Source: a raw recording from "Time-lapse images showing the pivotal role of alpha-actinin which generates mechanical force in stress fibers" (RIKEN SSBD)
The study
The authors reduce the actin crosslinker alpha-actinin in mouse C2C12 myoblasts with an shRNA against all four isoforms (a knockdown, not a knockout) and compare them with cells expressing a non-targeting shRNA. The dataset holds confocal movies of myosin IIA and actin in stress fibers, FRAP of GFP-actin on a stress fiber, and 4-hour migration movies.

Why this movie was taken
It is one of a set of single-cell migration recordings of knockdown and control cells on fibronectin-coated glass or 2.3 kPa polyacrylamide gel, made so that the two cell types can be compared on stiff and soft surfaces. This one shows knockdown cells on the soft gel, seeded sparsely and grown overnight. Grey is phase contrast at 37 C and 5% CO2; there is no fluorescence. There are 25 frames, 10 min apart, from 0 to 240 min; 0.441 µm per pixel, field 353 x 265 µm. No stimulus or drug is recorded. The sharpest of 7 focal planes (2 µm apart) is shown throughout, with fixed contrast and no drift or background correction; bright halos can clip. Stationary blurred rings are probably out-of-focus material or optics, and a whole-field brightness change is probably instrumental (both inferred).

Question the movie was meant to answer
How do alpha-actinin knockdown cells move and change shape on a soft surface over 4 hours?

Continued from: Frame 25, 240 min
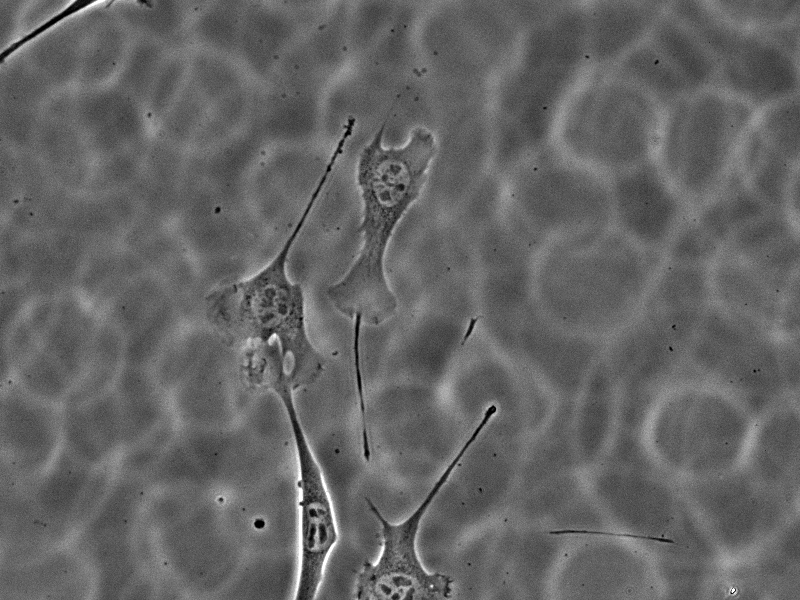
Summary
Myoblasts move by extending actin-driven lamellae, gripping fibronectin, contracting, and releasing the rear. Crosslinked actin bundles normally transmit that tension (PMC11347286). These knockdown cells kept every step, but coordinated them irregularly. The upper cell chased a lower-left lamella, approached its neighbour, and reversed by 60 min. It stalled between opposing ends from 80 to 100 min, then jumped about 15 µm and moved away until 150 min as individual lamellae formed and collapsed. Its nucleus turned mottled by 160 min, probably prophase. It rounded at 170 min, showed two lobes at 190 min, and began re-spreading at 200 min. Two nucleated daughters were visible at 210 min, confirming division, and they had probably fully separated by 240 min.

The lower cell drifted while a slender tail stayed anchored for over three hours, apart from a slip of about 10 µm at 60 min. The tail broke by about 220 min, and the cell then parted from the third cell, moved back toward a daughter and became spindle-shaped. Several processes were stretched thin, beaded and left on the gel. A third cell's arm repeatedly fanned and condensed. Contractility and adhesion were inferred from shape, not measured.

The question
The knockdown cells move intermittently and change direction often, and they cycle between multipolar, spindle and single-fronted shapes. By 160 min the upper nucleus had travelled about 110 µm but lay only about 36 µm from its start, after a detour that reached about 32 µm to the lower left at 40–50 min. The lower nucleus ended about 54 µm from its start. Lamellae turned over within 10–20 min, while some tails lasted hours and broke.

The movie answers this partly. Frames 0, 40, 160 and 240 min show the shapes and paths, but few cells are followed, contact complicates them, and division interrupts one track (170–200 min). Two companion recordings of control cells on the same gel caution against crediting the knockdown: one shows multipolar shapes, a very long tail that snaps, and a division like this one, while cells in the other are mostly compact spindles with shorter tails. So few cells cannot show a difference in frequency, and nothing here tests stiffness.

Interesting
1. The mother's tail survives rounding (170–190 min), and one daughter uses it as its front, its nucleus travelling about 58 µm between 210 and 230 min. One control division and one other knockdown division on the same gel show a daughter moving along a retained tail too, so this is probably ordinary myoblast behaviour rather than a knockdown effect. Retained adhesions may store a polarity cue, but that cause is a guess. Imaging paxillin and integrin through many divisions, and laser-cutting the tail during rounding, would test it.

2. A severed strand without a visible nucleus persists from 160 to 240 min. Both its ends shift about 8 µm toward the cut end by 190 min. A speck on the gel beside it stays put to within about 0.5 µm, so gel relaxation is unlikely, and elastic recoil should have pulled the cut end the other way. It could be a fragment that still moves by itself. I am confident of the shift, less so of the mechanism. Embedded beads plus actin and membrane reporters would test it.

3. The lower cell reverses its drift between 220 and 230 min. Its long tail had already broken by 220 min with no movement yet, and the jump coincides with its separation from the third cell. Either loss of hold, or contact with the daughter, could have redirected it. My confidence in the cause is low. Laser-severing tails of isolated cells, with traction force microscopy, in knockdown and control cells, would test it.

